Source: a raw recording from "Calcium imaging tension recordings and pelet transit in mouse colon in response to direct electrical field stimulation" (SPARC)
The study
Colons excised from adult mice were flushed and perfused with oxygenated Krebs-Ringer solution at 35 degrees. The effects of direct electrical stimulation on motility were studied by tension recording, pellet transit and calcium imaging of interstitial cells of Cajal (ICC), cholinergic neurons and nitrergic neurons.

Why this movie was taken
It is one of several ICC recordings from the middle colon, made while the proximal colon was stimulated (20 Hz, 10 s); it was not chosen for what it shows and may be uneventful. GCaMP6f is expressed in Kit-positive ICC; grey is widefield GCaMP signal, brighter when calcium rises. The file name says 20x and appears to indicate a female aged 90 days. There is one panel of 479 frames, each the mean of 5 raw frames, covering about 120 s (about 0.25 s a frame) if 0.05 in the name means seconds per raw frame. Scale is uncertain. Stimulus onset is not clearly given; "-10s" probably only repeats the duration. Averaging blurs fast events. Movement, focus drift and bleaching are uncorrected, so brightness changes need not be calcium. Contrast is fixed for the whole movie, gamma 0.8. No label identifies individual structures, including the round bright bodies.

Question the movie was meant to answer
Does calcium signal in ICC of the middle colon, or tissue movement there, change during the recording with proximal stimulation, and if so when, where and how?

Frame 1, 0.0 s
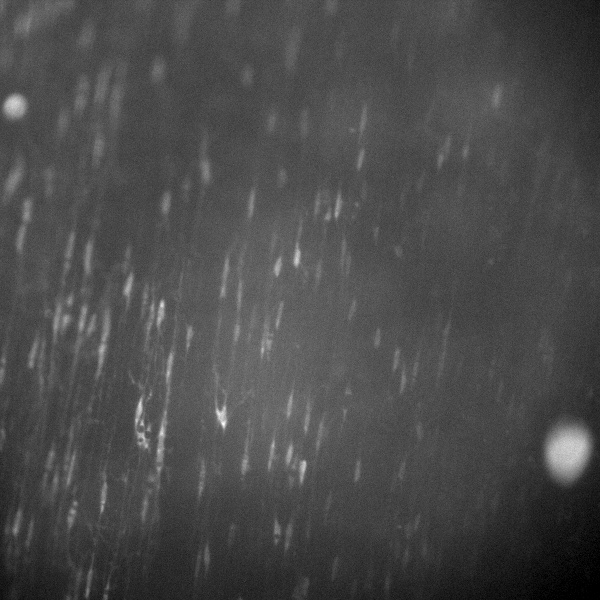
Interstitial cells of Cajal (ICC) lie among the smooth muscle and enteric nerves of the mid colon, and here Kit-positive ICC carry GCaMP6f, so their brightness follows cytosolic calcium. Most labelled cells are slender spindles with thin processes running in one shared direction, which suggests intramuscular ICC lined up along muscle bundles, though the frame does not say which layer. Two sharper cells with branching processes may be a different ICC class, perhaps nearer the myenteric plexus. The large round bodies are unidentified and too smooth to read as ICC.

In other work, ICC release calcium from stores, which opens Ano1 chloride channels; the resulting depolarization spreads through gap junctions to muscle. Excitatory nerves strengthen this calcium activity and nitrergic nerves suppress it. Stimulating the proximal colon therefore tests whether signals travelling along the gut, probably through enteric nerves, alter ICC firing or muscle movement here.

At this moment the spindles glow modestly and unevenly, brightest in the in-focus cells on one side and dim or blurred elsewhere, partly because the tissue is not flat in focus. One frame cannot separate resting GCaMP from active calcium release, or show whether the muscle is moving, so this serves as the starting reference rather than a proven quiet state.

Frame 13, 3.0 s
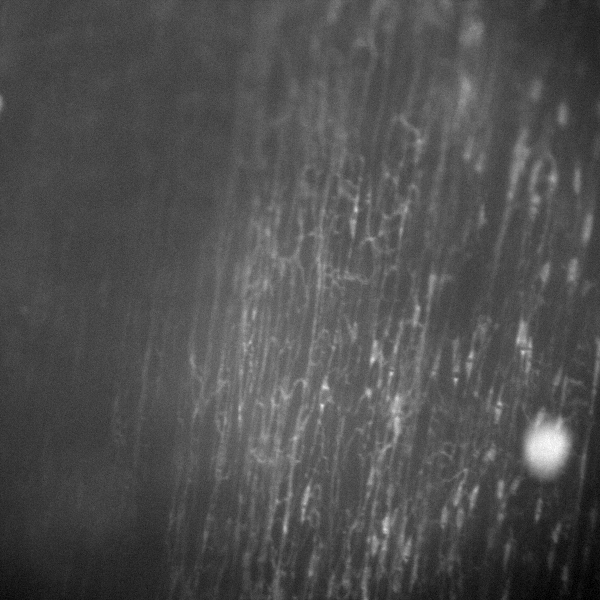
The ICC network fires a calcium wave that sweeps across the mid colon, moving sideways to the cells' long axis. First the spindles dim, those on the far side last, until most are barely visible by about 1.5 s. Calcium then rises at the opposite edge near 2.0 s, and the front crosses over half the field by 3.0 s, leaving cells behind it bright. At the front itself it is mainly parallel processes and a branching mesh, hidden before, that light up; nearby spindle-shaped bodies are only beginning to fill. Some branches run into such bodies, so mesh and spindles may be parts of one network, although a second ICC class is possible. The large round body brightens somewhat as it moves in from the shaded edge, but the mesh appears in strict spatial order, so focus shift alone is unlikely.

Such an orderly front suggests cell-to-cell spread, probably through gap junctions, though a travelling neural input could also do it. Both round bodies shift together as the wave enters, so the tissue moves slightly, perhaps by muscle contraction. The link to stimulation is unknown.

The first frame now looks like the tail of an earlier calcium event; 1.5 s is a better baseline.

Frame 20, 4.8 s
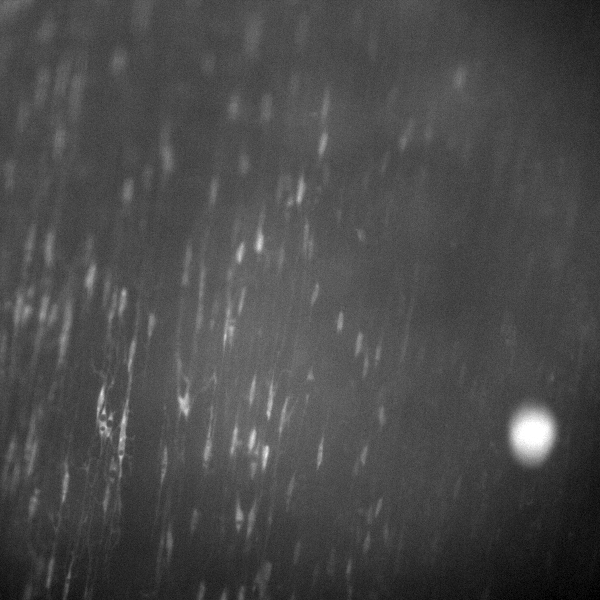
The calcium wave finishes crossing the ICC network, and the cells recover in the order they fired. The front reaches the far side by about 4.0 s, not quite 2 s after it entered, and there lights spindles and a sharply focused branching cell. Behind it, the cells that fired first dim strongly between 3.5 and 4.3 s, probably as pumps return calcium to stores or expel it.

Within any one patch, thin processes and mesh rise about 0.6 s before the spindle-shaped bodies and fall more than a second before them. The processes stay above half-brightness for under 1 s and the bodies for about 1.5 s, so the bodies are left as short, separate spots. Calcium may start in fine processes and fill the larger bodies later, with the processes clearing faster because of their high surface-to-volume ratio; or a leading mesh of one ICC class may drive spindles of another.

The large round body drifts in the wave's direction, consistent with muscle contraction, though passive movement is possible. The return of the half-lit pattern supports the first frame being an earlier wave's tail, hinting at a rhythm near 5 s.

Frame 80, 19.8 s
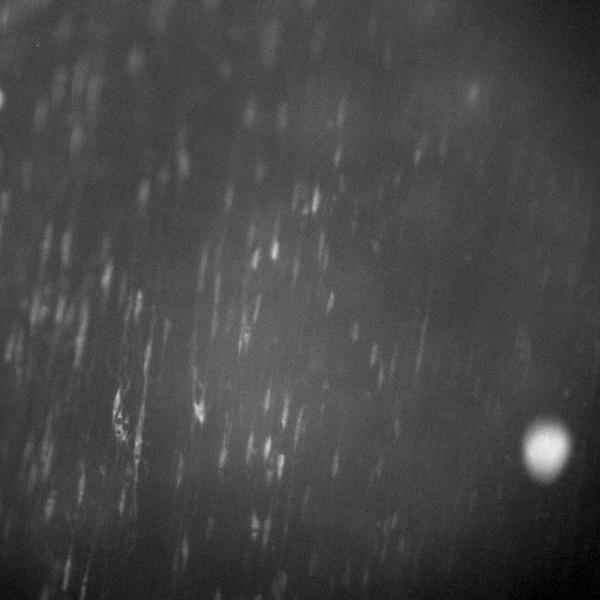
The ICC network keeps firing as a steady pacemaker, with calcium waves returning about every 5 s, or roughly 12 per minute. Near 7.3, 12.3 and 17.3 s a front has again advanced from the same edge, lighting the same mesh and spindles; near 9.8, 14.8 and 19.8 s those cells are dark while cells on the far side are still fading. This firmly supports the earlier hint of a rhythm.

The fixed direction suggests a leading pacemaker site outside the field, with neighbours entrained probably through gap junctions. In other work on mouse colon, submucosal ICC carry regular propagating waves at 8 to 22 per minute (PMC7806270), whereas intramuscular ICC fire irregularly from many sites (PMC6416298). The rhythm here therefore fits a pacemaker network better than independent intramuscular cells. The spindles are dimmer at 19.8 s than at 4.8 s, but the large round body also dims as it moves toward the shaded edge of the view, so weaker firing is not shown.

The tissue has shifted against the wave's direction since 4.8 s, yet it was back near its 4.8 s place at 14.8 s, so movement does not repeat faithfully with every wave. That weakens the link to local contraction; pulling from elsewhere is possible. No clear response to stimulation appears.

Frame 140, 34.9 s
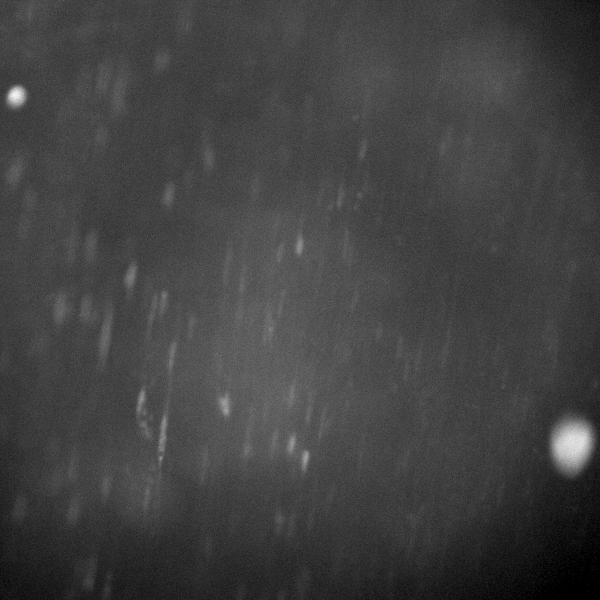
The ICC pacemaker rhythm continues without a break. Waves from the same edge light the mesh and parallel processes near 22.3, 27.4 and 32.4 s, with most of the network quiet between them. Far-side spindles are fewer and dimmer at 34.9 s than at 19.8 s, but the cells are probably not firing more weakly. At 32.4 s the mesh beside the large round body has already faded, although it was lit at the same tissue position at 22.3 s. The network is therefore further through its cycle at each look, which fits a period slightly under 5 s, about 4.8 to 4.9 s. This phase drift probably also accounts for some of the earlier dimming; defocus may add to it now.

The tissue drifts against the wave's direction by 27.4 s, returns, and does so again by 34.9 s, taking several seconds each way, once mid-wave and once in the quiet phase. Its movement thus seems uncoupled from local waves, probably pulled by contraction elsewhere. No stimulus-linked change in rhythm is evident.

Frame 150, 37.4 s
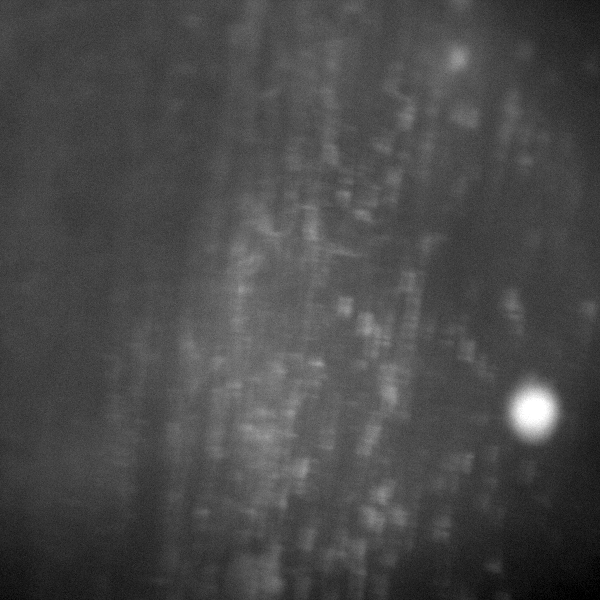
The ICC pacemaker fires its next wave, and this time a much larger tissue movement follows. Calcium enters at the usual edge by 35.4 s, lights the mesh and parallel processes through 36.2 s, and by 37.4 s has crossed more than half the field. In the middle of the network this wave comes about 4.5 s after the previous one, against 4.8 to 5.1 s for the earlier cycles. The pacemaker may therefore be starting to quicken, although one short cycle is weak evidence.

From about 36.4 s the ICC smear sideways and the large round body looks rounder and brighter. The smear follows the direction of motion and the body is leaving the shaded edge, so sideways sliding explains most of this. Both round bodies slide in the wave's direction and along the cells' axis, and the small one leaves view. The muscle is probably contracting strongly, about a second after calcium arrived, so movement may not be wholly uncoupled from the waves as it seemed. Pulling from elsewhere, or nerve-driven contraction triggered by stimulation, remains possible. Smearing now prevents comparison of calcium amplitude.

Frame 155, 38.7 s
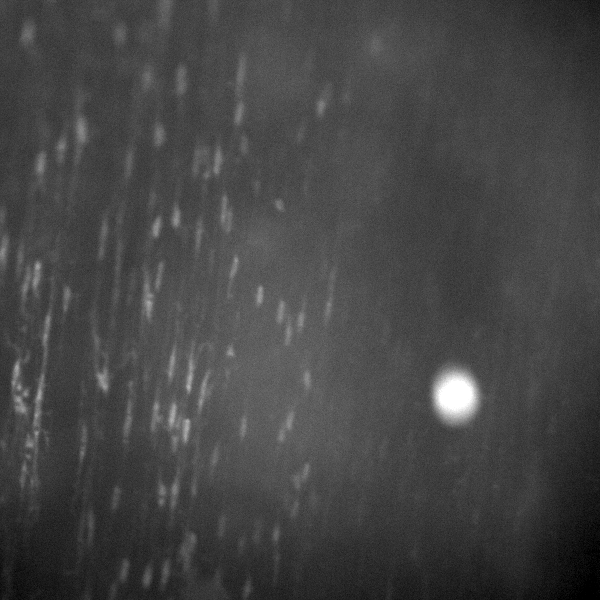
The ICC network completes this calcium cycle while the tissue slides beneath it. Cells around the large round body, on the side where the wave entered, go dark by 38.4 s and stay dark in sharp focus, so their calcium has probably fallen. Farther along the wave's path, spindles remain lit as separate bodies, and ICC at the far side, including a branching cell, still show bright processes. Recovery therefore follows firing order, about 3.3 s after entry, much as in the first wave; the large movement has not visibly disrupted it.

The tissue moves in the wave's direction, fastest until about 38 s, then almost settles. Along the wave's path the whole field shifts by a similar distance, with little local shortening. Along the cells' axis the entry side moves almost twice as far as the far side, so the sheet also turns by a few degrees. Both point to pulling by muscle contracting or relaxing elsewhere; nerve-driven contraction remains possible. Cells sharpen as sliding slows, so the earlier blur came mainly from motion.

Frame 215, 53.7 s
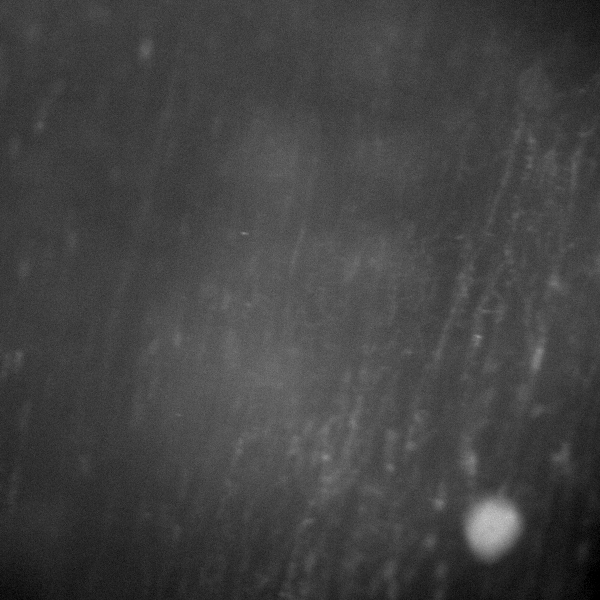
The mid colon now moves repeatedly and far more than before 35 s, while ICC calcium waves persist and come closer together. Followed in the moving tissue, waves pass the middle of the network near 41.2, 45.6 and 49.8 s, and another is entering at 53.7 s. The cycle has shortened from nearly 5 s to a little over 4 s, so the pacemaker is quickening while the muscle moves.

The tissue first jumps farther in the wave's direction, until 42.7 s. It then slides back against it by more than half the field within 4 s, carrying the large round body from view while the small one crosses the far side, and returns by 51.2 s. From 43 to 46 s the calcium front seems to hang near the entry edge, partly because the tissue carries the firing cells backward as fast as the wave advances. The cells' axes are tilted by about 10 degrees by 51 s, so the tissue rotates or shears as well. Muscle is probably contracting strongly here or nearby. Stimulated enteric nerves could drive both changes, as could a spontaneous motor complex.

At 53.7 s thin processes glow weakly on the entry side while the far side is nearly dark, as expected early in a new wave. Motion and defocus still prevent comparison of calcium amplitude.

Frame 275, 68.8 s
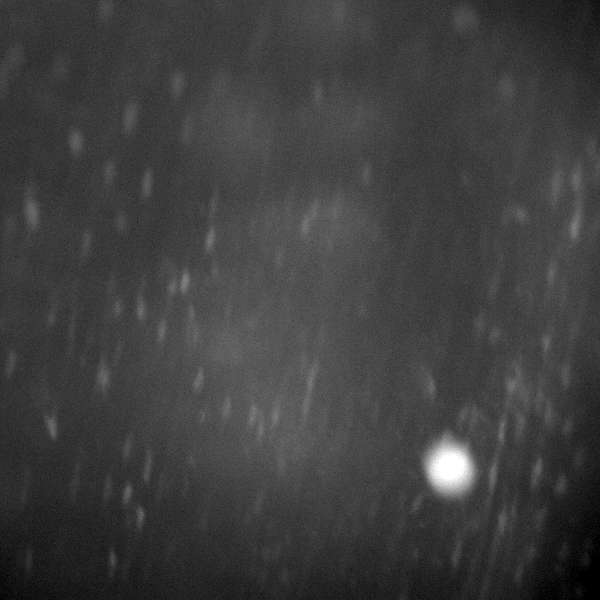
The ICC network now fires faster, with a calcium wave about every 4.0 s instead of nearly 5 s. The mesh and parallel processes light across the middle at 58.7 s, yet by 61.3 s those cells are dark and a new wave has reached the entry side. Spindles stay lit along its path at 63.8 s, the mesh fires again by 66.3 s, and at 68.8 s entry-side processes glow while far-side spindles fade. Fronts still come from the usual edge and cross the middle at much their original speed, so the leading site is firing more often rather than the waves changing course.

The tissue moves less, sliding slowly in the wave's direction until about 60 s and then mainly along the cells' axis. The fast rhythm therefore outlasts the largest movements. Excitatory nerve input probably speeds the pacemaker, although lost inhibition, stretch or a shifted pacemaker site could too. Stimulus timing remains unknown.

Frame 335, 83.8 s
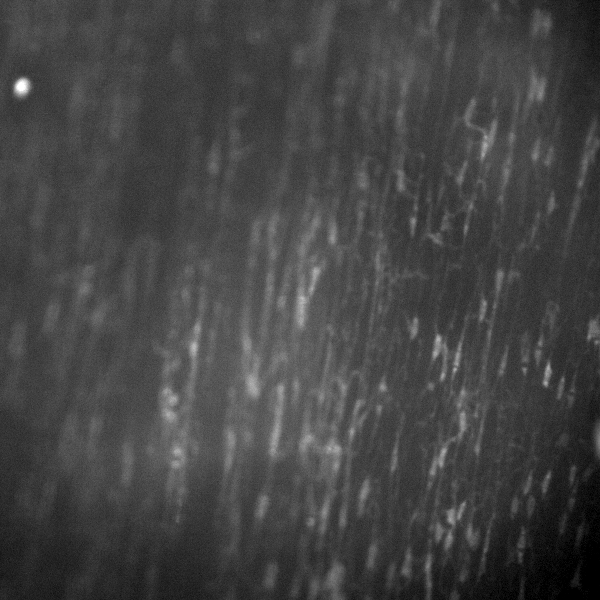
The ICC pacemaker keeps sending calcium waves at a fast rate, about every 4.2 s, and for several cycles the tissue now jerks once with each wave. The mesh is lit mid-field at 71.3 s, the entry side glows faintly at 73.8 s, and at 76.3 s mainly spindles remain. Entry-side mesh and processes fire again at 78.8 s, go dark by 81.3 s and are bright past the middle at 83.8 s.

As the waves of about 70, 74.5 and 78.7 s reach the middle, the whole field jumps along the cells' axis within about a second, by nearly a tenth of the field or slightly more, then slides back over the next few seconds. Before 35 s no such lockstep was seen. ICC waves may now be triggering a phasic muscle contraction each cycle, although three repeats cannot prove it. The field moves nearly as one, so the contracting muscle is probably mostly outside it, pulling these cells along. Excitatory nerve drive could bring the muscle closer to threshold, so that each wave produces movement.

The jerking has stopped by the wave near 83 s. Meanwhile the large round body slides against the wave's direction until it is nearly out of view, and a small one reappears at the far side, probably as muscle here or nearby relaxes. The sharp network at 83.8 s partly reflects less motion, so stronger calcium firing is not shown.

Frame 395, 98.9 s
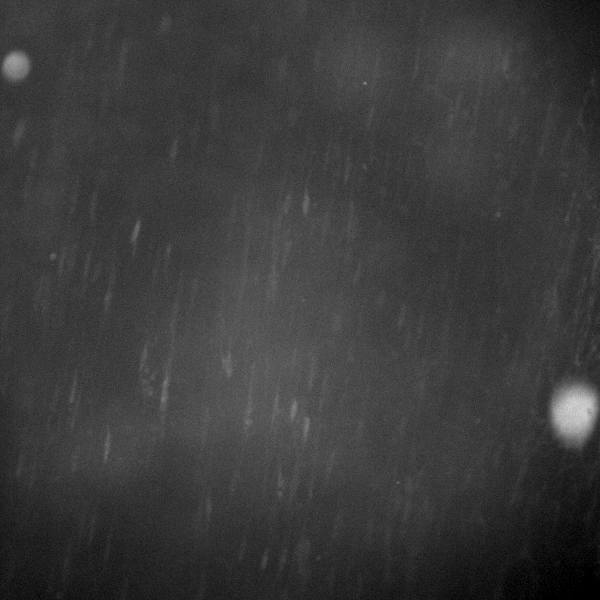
The ICC pacemaker is still firing fast, with waves entering from the usual edge and crossing the middle about every 4.2 s rather than the initial 4.8 to 5.1 s. A nearly dark network at 86.4 s gives way to lit spindles across the field by 88.9 s, as entry-side processes fade. A new front half-crosses by 91.4 s, leaves only spindles by 93.9 s, and the next nearly fills the field at 96.4 s. At 98.9 s spindles are faint while processes at the entry edge glow weakly, probably the following wave.

The quiet phases are probably low calcium, because in-focus spindles remain visible. At 96.4 s fine branches link the parallel processes, consistent with cell-to-cell spread. Better far-side focus contributes to that sharpness, so amplitude cannot be compared.

The tissue no longer jerks along the cells' axis with each wave. Instead it sways slowly along the wave's path: against it until about 88 s, with it by 91.9 s, and back again. Fast pacing can thus persist after wave-linked movement has faded here. Sustained excitatory drive or a changed pacemaker site could explain it.

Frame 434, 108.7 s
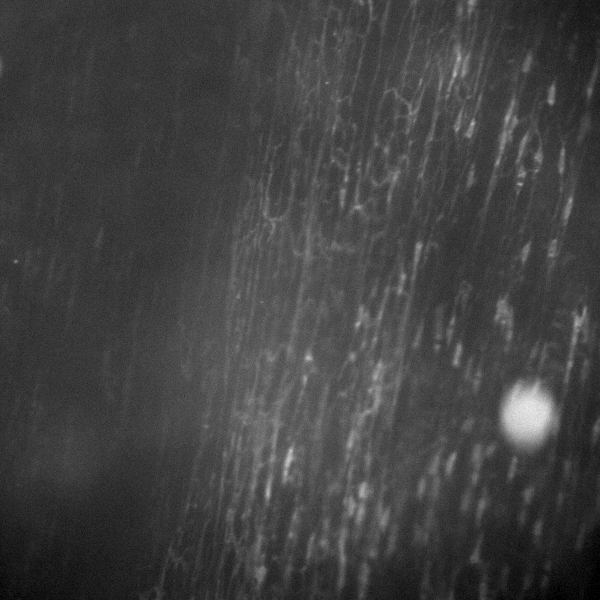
The ICC pacemaker keeps its fast rhythm, firing about every 4.2 s, but each wave now travels more slowly. The weak entry-edge glow at 98.9 s was indeed a new wave, since its front has passed the middle by 100.4 s. The next half-crosses at 103.9 s and is near the far edge at 105.4 s, and another is past the middle at 108.7 s. Watching one front advance confirms that waves still enter from the usual edge. The last two need about 1.2 s to cross the central half of the field, against about 0.9 s for the first waves. The pacemaker site fires often while conduction between cells weakens or takes a longer route; the pace alone is unlikely to cause this, since crossing was fast when pacing was fastest.

Mesh and thin processes light near each front, about 0.7 s before the spindles, then vanish while sharp spindles stay lit at 102.2 and 106.9 s. Focus therefore does not explain their earlier, shorter calcium rise, leaving faster clearance or a different ICC class.

The tissue rocks slightly along the wave's path about every 8 s, roughly half as often as the waves come, so one wave does not produce one sway. If stimulation triggered the movement near 36 s, the fast rhythm has far outlasted its 10 s, suggesting lingering excitation, though a spontaneous change is possible.

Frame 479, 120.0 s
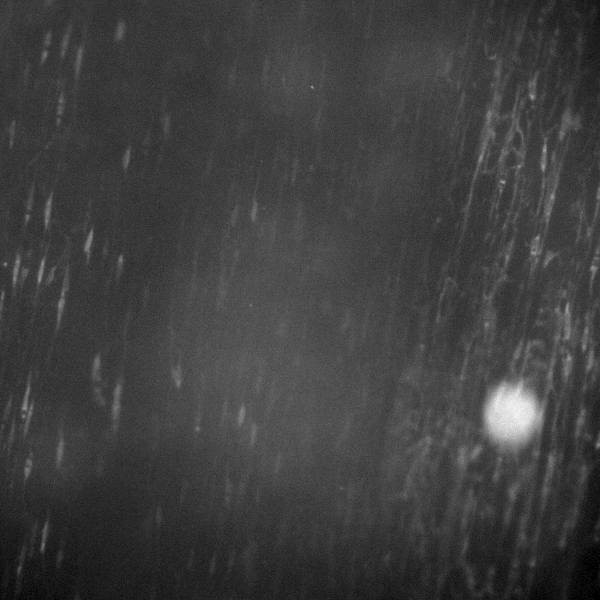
The ICC pacemaker ends the recording still firing fast, about every 4.2 s, so its pace has not returned to the initial 4.8 to 5.1 s. Fronts on the entry side near 112.5, 116.2 and 120.0 s alternate with waves seen farther along at 110.5, 114.5 and 118.0 s. The waves have slowed further, taking about 1.4 to 1.6 s over the central half of the field. At 116.2 and 120.0 s far-side spindles are therefore still lit as the next front enters, because the slower crossing plus calcium recovery nearly fills the shorter cycle.

Thin processes overlying the large round body light with each front and vanish between, while that body stays visible. This supports true calcium cycling in ICC, with the body in another plane.

The tissue sways only slightly along the wave's path, then drifts in the wave's direction. A still smaller shift along the cells' axis recurs about 2 s after each front, so waves may again be producing weak contractions; fast pacing does not require large movement. Overall, the cycle began to shorten in the wave that preceded the strong movement near 36 s, reached about 4.0 s between 54 and 66 s, and settled near 4.2 s. Lingering excitatory nerve input could explain both changes, but without a marked stimulus a spontaneous change cannot be excluded.

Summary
ICC in the mid colon act as a coupled pacemaker network: calcium rises in one cell group, then its neighbours, probably via gap junctions. In other work, ICC calcium opens Ano1 channels and the depolarization spreads to muscle; submucosal ICC of mouse colon carry such regular waves (PMC7806270). Here, waves entered from one edge, crossed the field sideways to the cells' long axis in about 2 s, and left cells to recover in firing order. Mesh and thin processes lit first and briefly, for under 1 s; spindle-shaped bodies followed about 0.6 s later and stayed bright longer, about 1.5 s.

Until about 32 s, waves came every 4.8 to 5.1 s with small tissue shifts. The next cycle was about 4.5 s, and from about 36 s the tissue slid far and later tilted while waves continued (38.7 s). The cycle shortened to about 4.0 s between 54 and 66 s, then stayed near 4.2 s to the end, still from the same edge. From about 69 to 80 s the tissue jerked along the cells' axis once per wave. Large movement subsided after about 90 s, but fast pacing did not, and from about 104 s each wave crossed more slowly. At 120.0 s, a new wave enters while far-side spindles remain lit from the previous one.

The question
The movie answers partly. Both calcium rhythm and movement change, but this recording does not mark the stimulus. Movement changes from about 36.4 s: frames to 38.7 s show the large round body and ICC sliding together along the wave's path, and by 53.7 s the cells' axes have tilted by about 10 degrees. ICC rhythm quickens gradually across the field, beginning with the wave of 36 s, so neither change clearly leads. Cycle length must be read in the moving tissue, because sliding shifts when a front reaches any fixed point. Wave amplitude cannot be judged through movement, focus change and bleaching. Three other ICC recordings from this study also begin large movement near 38 to 40 s. Two then quicken from about 5.1 s to 4.0 to 4.4 s, and the third from 4.5 to 3.8 s late in its recording. Shared timing makes proximal stimulation acting through enteric nerves more likely than coincidence, though none is an unstimulated control.

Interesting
1. The pacemaker sped up while wave direction persisted. A distant leading site may fire more often under lingering excitatory drive, or stretch may speed it. I am sure of the speeding, unsure of the cause. Late waves also slowed their crossing, though not when pacing was fastest, so firing rate and conduction may be controlled separately. Marked stimuli, unstimulated controls, tetrodotoxin or atropine, and a muscle relaxant would separate these.

2. Mesh and processes led the spindle bodies in every wave measured, early and late, and darkened first, even in focus (102.2, 106.9 s). Some branches run into spindle bodies, so calcium may start in processes and fill the cell body later; alternatively one ICC class drives another. I am confident of the order, less so of its cause. Confocal imaging by layer, with tracing of individual cells, would test it.

3. Waves continued through both large and small movement, yet tissue jerked in step with them only at times, clearly at 69 to 80 s and weakly after 100 s. ICC waves alone may not set contraction strength; nerves may gate it. I am moderately sure, since the field moves nearly as one and could be pulled from elsewhere. Simultaneous local tension, muscle calcium and ICC imaging, with nerve blockade, would test this.

